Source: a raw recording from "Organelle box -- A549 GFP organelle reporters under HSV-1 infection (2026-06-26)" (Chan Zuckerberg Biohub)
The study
Live A549 human lung adenocarcinoma cells, each well carrying one GFP-tagged organelle marker, are left uninfected or infected with mCherry-tagged herpes simplex virus 1 (HSV-1) at MOI 3 and imaged on a spinning-disk confocal. The collection allows organelle markers to be compared with and without virus; for this marker there are 32 infected fields (wells B6, C6) and 9 uninfected fields (well A6).

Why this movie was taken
It is one infected field among many, not chosen for what it shows. Top left: GFP-tagged CLTA, a marker for clathrin-coated vesicles (maximum projection, which may not span the whole cell depth). Top right: label-free phase reconstructed from brightfield, one plane. Bottom left: the virus's mCherry, which reports infected cells, one plane. Bottom right: Hoechst (DNA), one plane. There are 7 frames, at 0, 3, 6, 9, 12, 15 and 18 h after virus was added; 0.352 µm per pixel. Contrast is fixed, with gamma 0.7; the brightest parts can saturate. Bleaching, drift and focus are uncorrected, and cells can move, divide or detach unseen between frames.

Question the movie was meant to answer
Do the clathrin marker, cell shape, nuclei and viral mCherry signal change over 18 h after HSV-1 is added, and if so when and in which cells?

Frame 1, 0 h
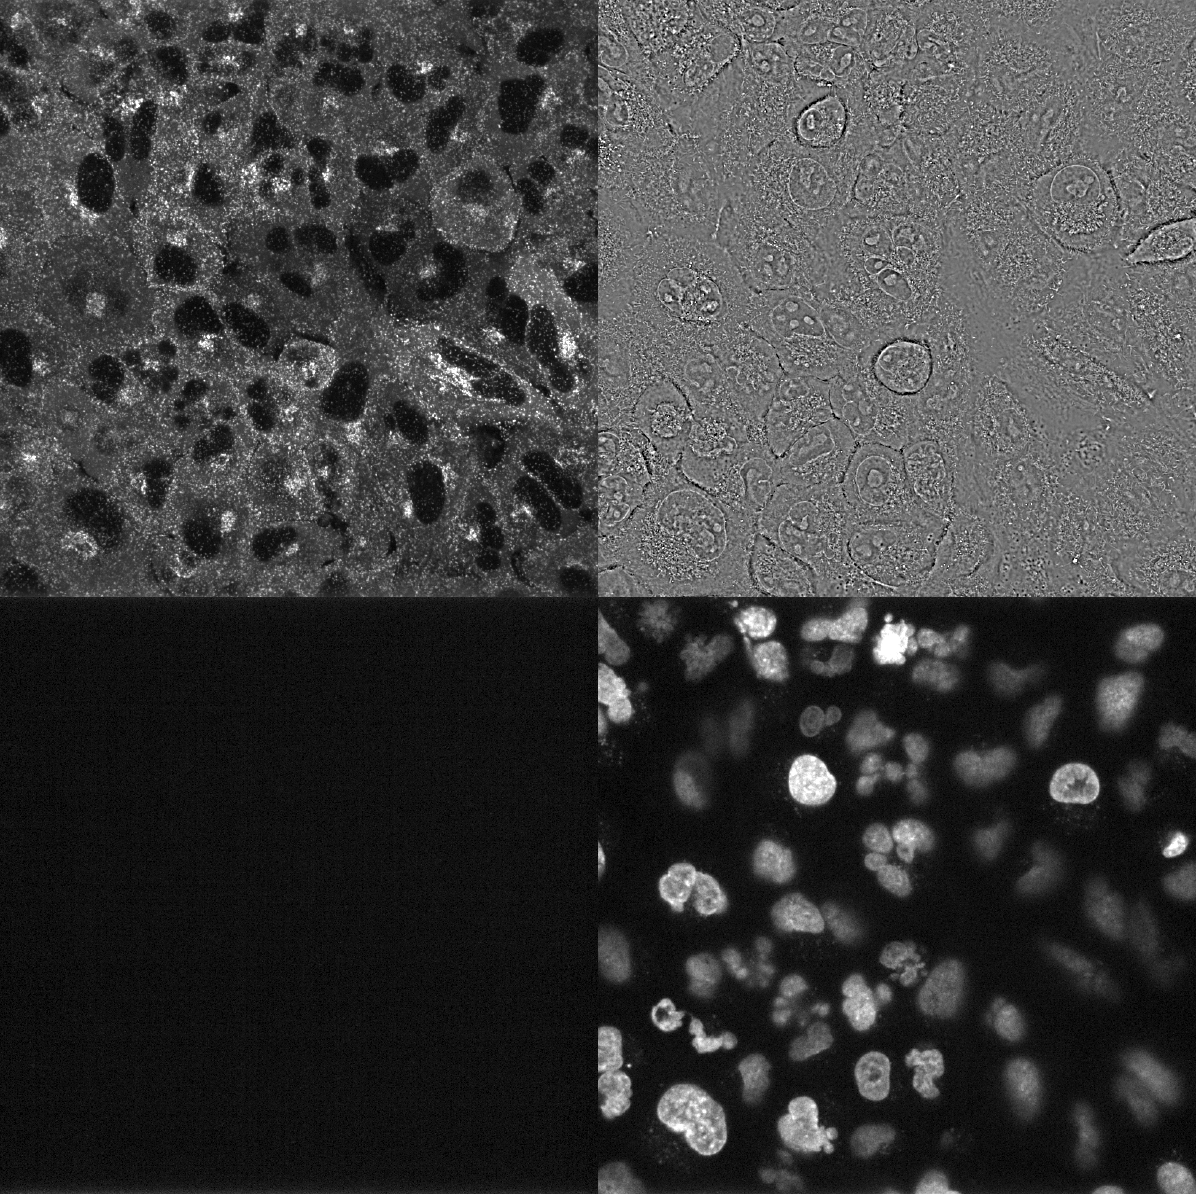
These A549 cells form a nearly continuous epithelial sheet whose clathrin machinery is working before any viral gene expression shows. Clathrin light chain A helps build the coats that bud vesicles from the plasma membrane and sort cargo at the trans-Golgi network and endosomes. CLTA-GFP fits that division of labour: scattered puncta are probably surface pits and endosomal carriers, brighter clusters beside many nuclei probably mark the Golgi region, and a diffuse cytoplasmic haze probably includes unassembled protein. Nuclei largely exclude it.

HSV-1 delivers its DNA to the nucleus, where it transcribes and replicates its genome and assembles capsids, which then acquire their envelopes on trans-Golgi or endosomal membranes. The experiment therefore asks whether infection reorganizes clathrin compartments as it remodels nuclei and cell shape.

At 0 h the mCherry panel is at background, so no cell shows detectable viral protein; entry itself could not be judged from this. The sheet is already abnormal, though: many nuclei are lobed or split into clusters of small bodies, matched by multiple voids in CLTA-GFP, and a few cells are rounded. That suggests earlier faulty divisions or stress, with some cells perhaps dying, so later nuclear fragmentation or rounding cannot automatically be blamed on the virus.

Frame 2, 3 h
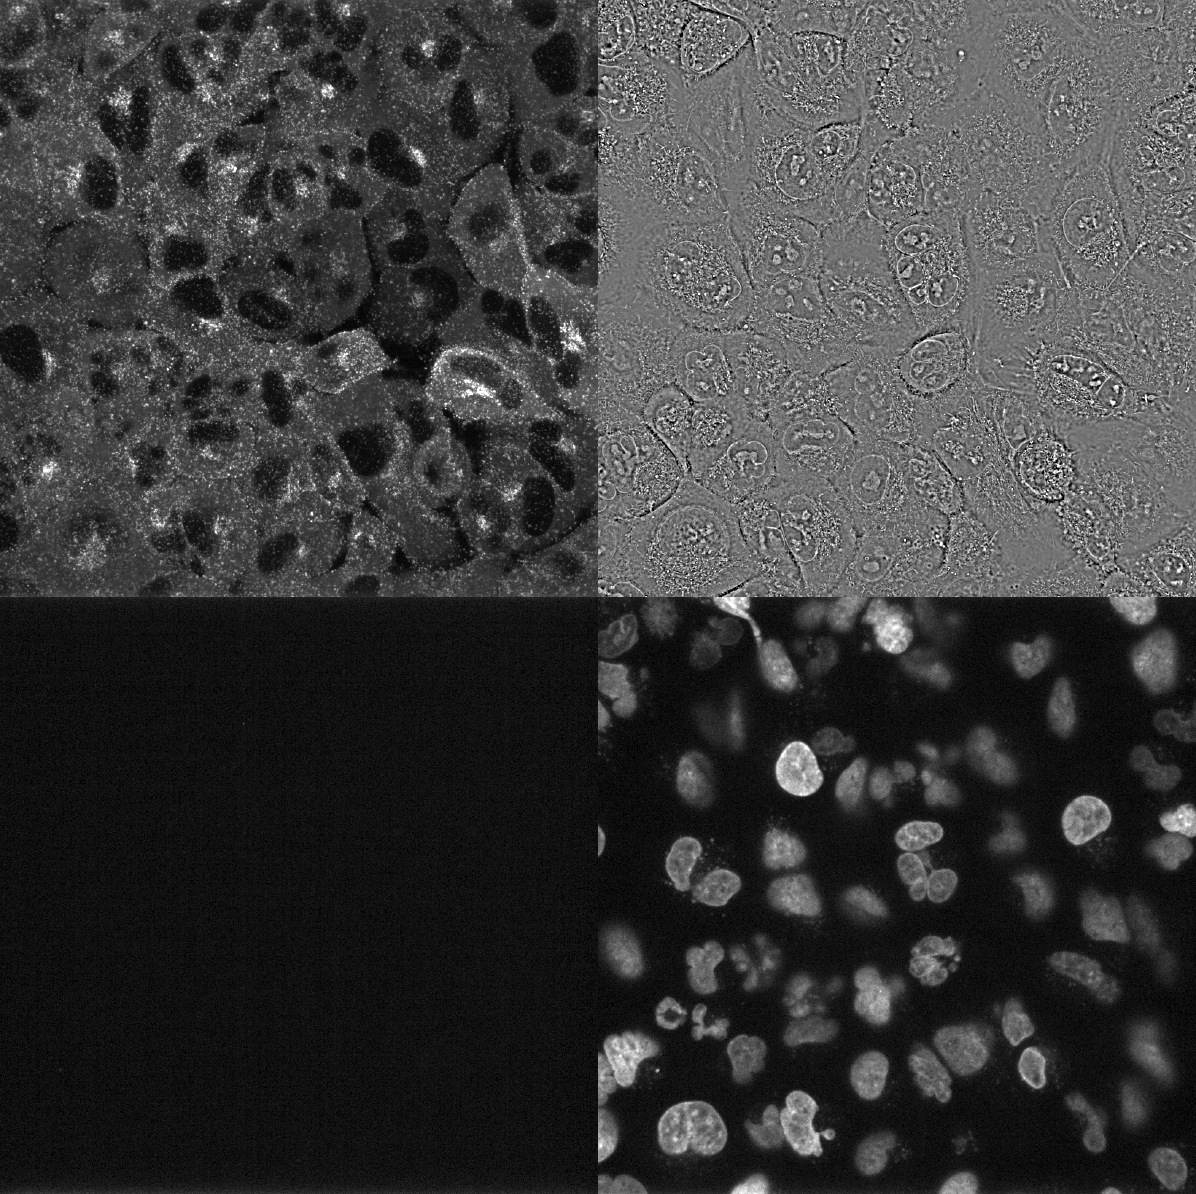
The infection is still silent at 3 h: no cell shows mCherry above background. In other HSV-1 infections immediate-early genes are already active by now, so viral transcription may have begun, but the reporter takes time to accumulate and this movie cannot show it.

The sheet itself is restless. Cells shift position, and dark gaps open between several CLTA-GFP cells on the right, probably from migration or retraction of their edges. One previously rounded cell near the centre becomes more angular, so its rounding was not terminal. CLTA keeps its puncta and juxtanuclear clusters, with no field-wide redistribution.

Near the upper edge, two nuclei that lay close together have moved apart, joined by a Hoechst-positive strand, probably a chromatin bridge stretched by migration. Many lobed or multi-part nuclei persist without condensing, which favours earlier faulty divisions over widespread apoptosis. Sharper chromatin in some nuclei may reflect focus, so it is not evidence of viral remodelling.

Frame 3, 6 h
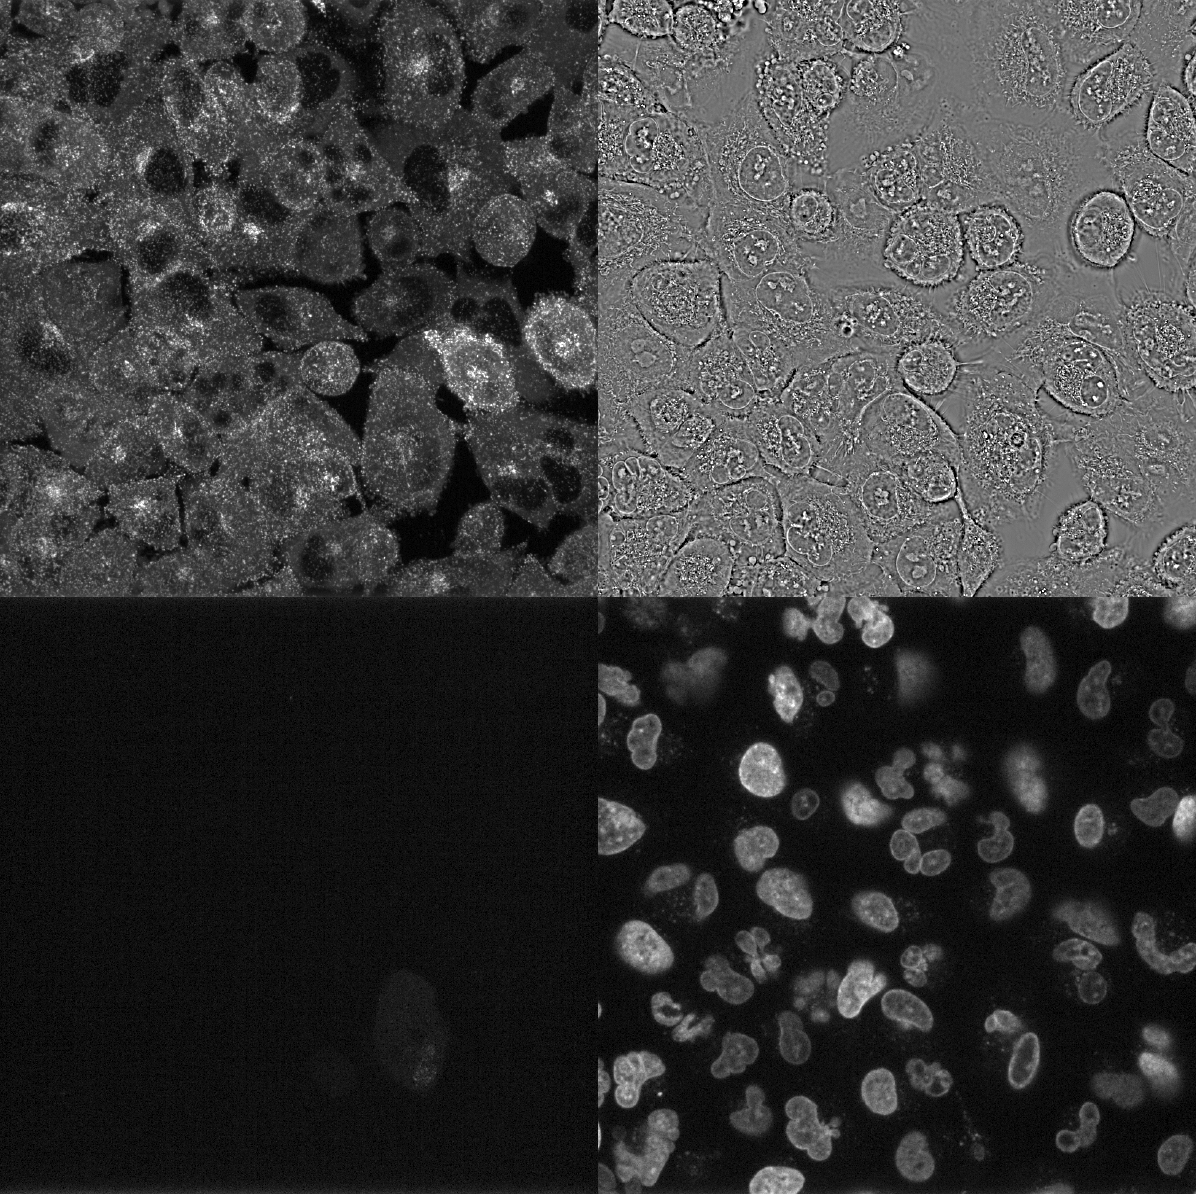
Viral protein becomes detectable by 6 h, in just one or two cells. A large cell right of centre in the lower half shows faint, diffuse mCherry with a brighter granular patch over its nucleus; a rounded neighbour is barely above background. The brighter cell's Hoechst signal forms a rim around a dim interior, which fits viral replication compartments pushing host chromatin outward. Similar rims now mark about a fifth of nuclei, nearly all in mCherry-negative cells, against at most one in twenty in two uninfected fields. Nuclear remodelling has therefore probably begun before the reporter shows, although rounding can also lift nuclei into focus.

Cell shape changes much more widely than mCherry. Many cells round up or retract, and gaps widen from about 1% to 5% of the field, probably as adhesions and the cytoskeleton loosen. Two other infected fields also retract in this interval, whereas the two uninfected fields close their gaps. Infection not yet reported by mCherry, or something added with the virus, is therefore likelier than general stress; the uninfected fields started sparser, which limits the comparison.

CLTA puncta persist, but nuclear voids fill in: signal over nuclei rises from about 0.4 to 0.7 of that around them, a change absent without virus. Rounding stacks cytoplasm over nuclei in the projection, so true clathrin redistribution remains unproven.

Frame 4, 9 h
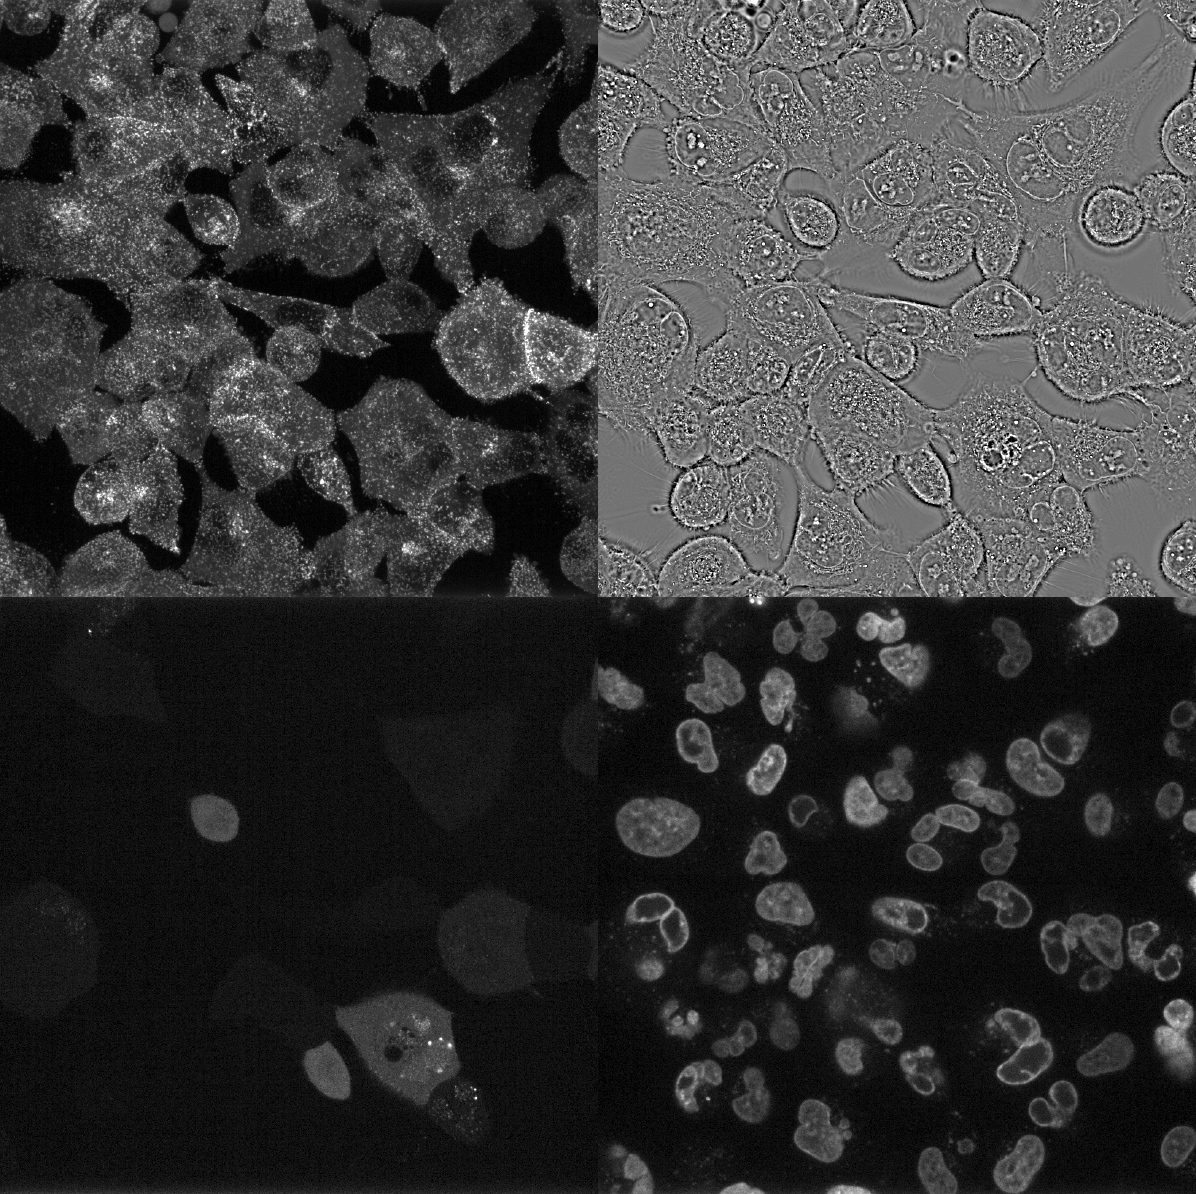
Viral gene expression is now spreading across the sheet, but very unevenly. The large cell first seen at 6 h has brightened strongly, with granular mCherry patches and puncta mostly over its two nuclei and unlabelled vacuole-like voids beside them. Its compact neighbour is now bright too, as is a small round cell above that was at background. Several others show only faint signal. Cells probably differ in genome dose or in when infection took hold, and small cells may look brighter because the protein is concentrated.

Hoechst forms rims around dim interiors in both nuclei of the large cell, in the small round cell and in a faint binucleate cell at the left. Rims mark about 60% of mCherry-positive nuclei but also about a third of nuclei still at background, and none in two uninfected fields at this time. This strengthens the case for replication compartments displacing chromatin, beginning in some cells before the reporter is detectable.

The sheet breaks up as cells contract, leaving gaps over about 17% of the field and retraction fibres, including around mCherry-negative cells; uninfected sheets are closing instead. CLTA puncta persist. The large infected cell has no compact juxtanuclear cluster, but compact infected cells keep coarse ones, so clathrin shows no uniform response. A CLTA-rich line between two faintly infected cells could be overlapping membrane or local endocytosis.

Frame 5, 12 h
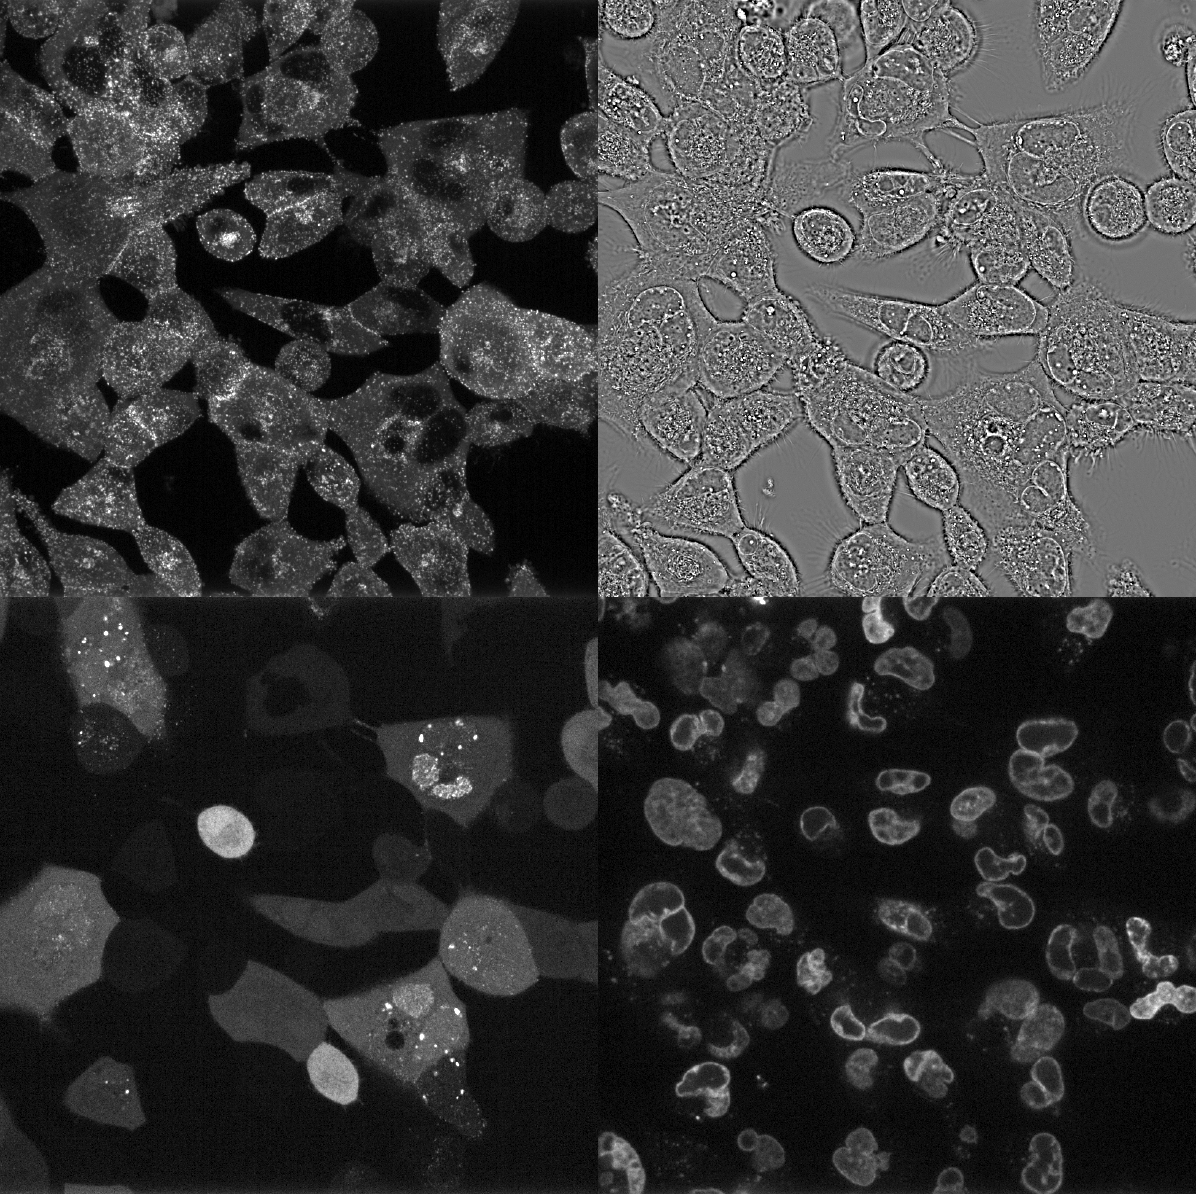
Viral protein production is accelerating and recruiting more cells, with about half of nuclei now above mCherry background. Cells that were faint at 9 h, including the binucleate cell at the left, an angular cell in the lower middle and a polygonal cell at the upper right, are now plainly mCherry-positive; neighbours remain dim, so infection is still asynchronous.

Infected nuclei also differ within one cytoplasm. In the polygonal cell, granular mCherry fills the lobes of one nucleus to about twice the level of its partner, which holds only scattered puncta just inside its chromatin rim; the large cell's two nuclei also differ, though both exceed the cytoplasm. Probably each nucleus received or amplified viral genomes separately, although a single plane could hide some signal. The granules may be replication or capsid-assembly sites; the bright puncta in these two cells lie within the nuclear area too, so they are more likely nuclear viral protein or aggregates than endosomes.

Hoechst rims are clear in the angular cell's two nuclei, supporting chromatin displacement.

CLTA puncta persist. The brightest round cell keeps a compact juxtanuclear cluster, and the large cell, which lacked one at 9 h, has gathered CLTA around its vacuole-like voids as its nuclear voids sharpen. Clathrin clusters can therefore reform during infection, perhaps as cells flatten again. The CLTA-rich line between cells has faded.

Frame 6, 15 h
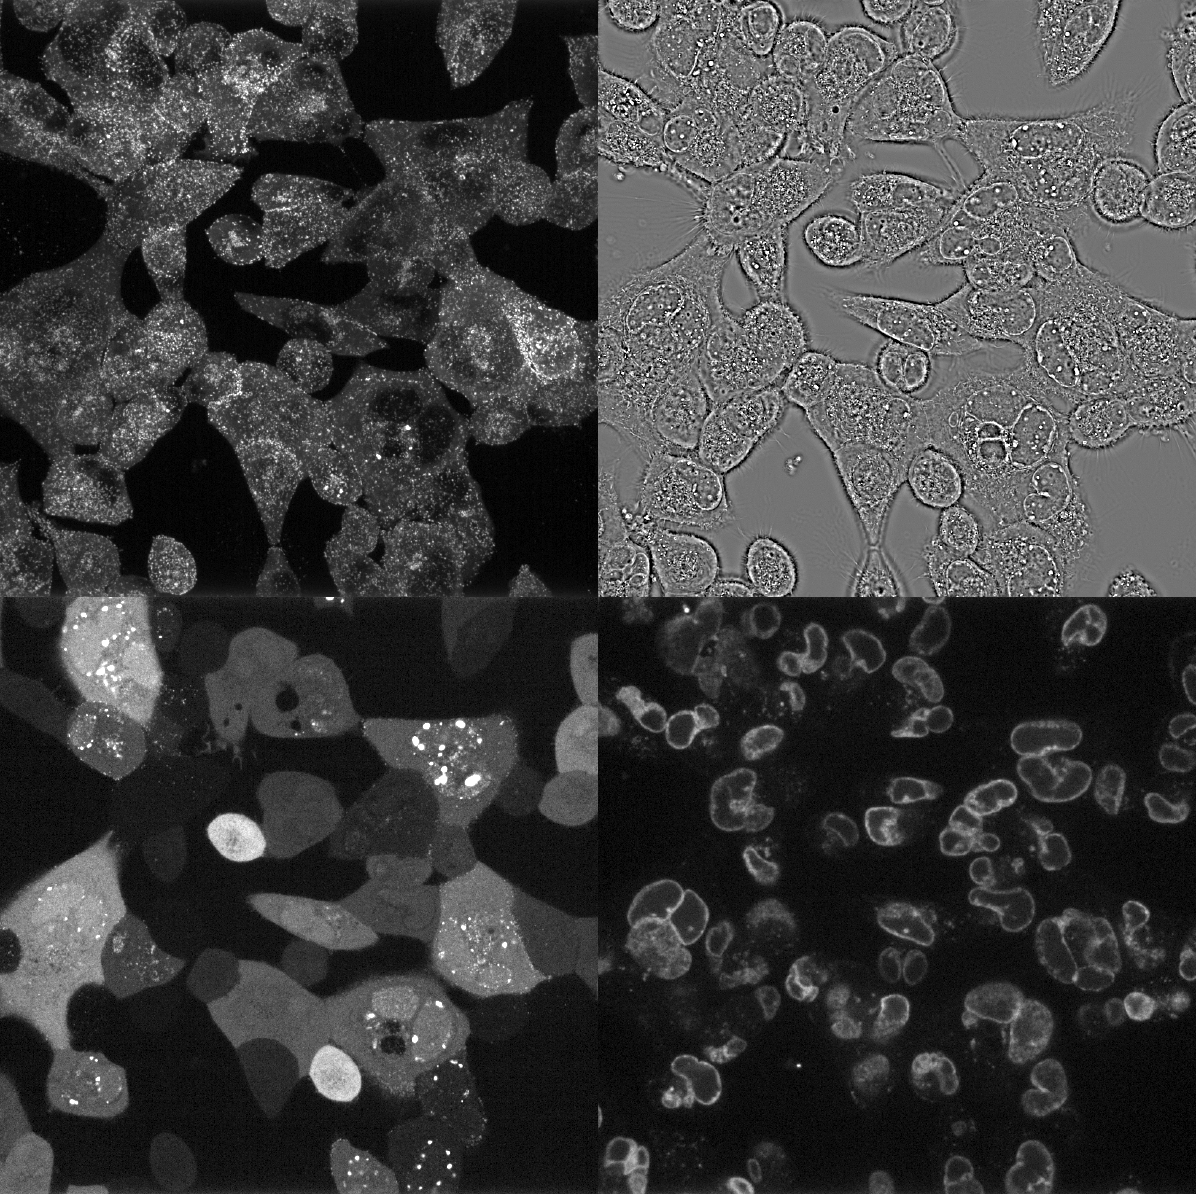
Infection has become the sheet's dominant state: most cells now carry some mCherry, though levels still vary widely. The binucleate cell at the left and the cell at the upper left brighten strongly and gain puncta, while former background cells become faintly positive, probably through delayed expression or secondary spread.

Viral protein is also reorganizing inside nuclei. In the polygonal cell, fine granular mCherry gives way to a few bright bodies up to about 4–5 µm across, nearly all within the Hoechst-rimmed nuclei. Fusion or growth of nuclear assembly sites could explain this, as could protein aggregation or a focal shift; export to the cytoplasm is not what the bodies show. Its two nuclei, unequal at 12 h, now have similar mCherry, so the earlier inequality was at least partly timing.

Hoechst rims mark about 60% of nuclei, including faintly positive cells, and the polygonal and binucleate cells' nuclei are larger than at 9 h. Both fit expanding replication compartments; chromatin displacement may precede strong reporter signal.

The brightest round cell's CLTA cluster has loosened, whereas strong perinuclear CLTA persists in some dim cells. This hints at late Golgi or endosomal dispersal, though reorientation could contribute. The CLTA-rich line between the two right-hand cells is visible again, so that contact keeps or rebuilds it. Gaps persist, but a rounded infected cell at the right has respread, so rounding is reversible even during infection.

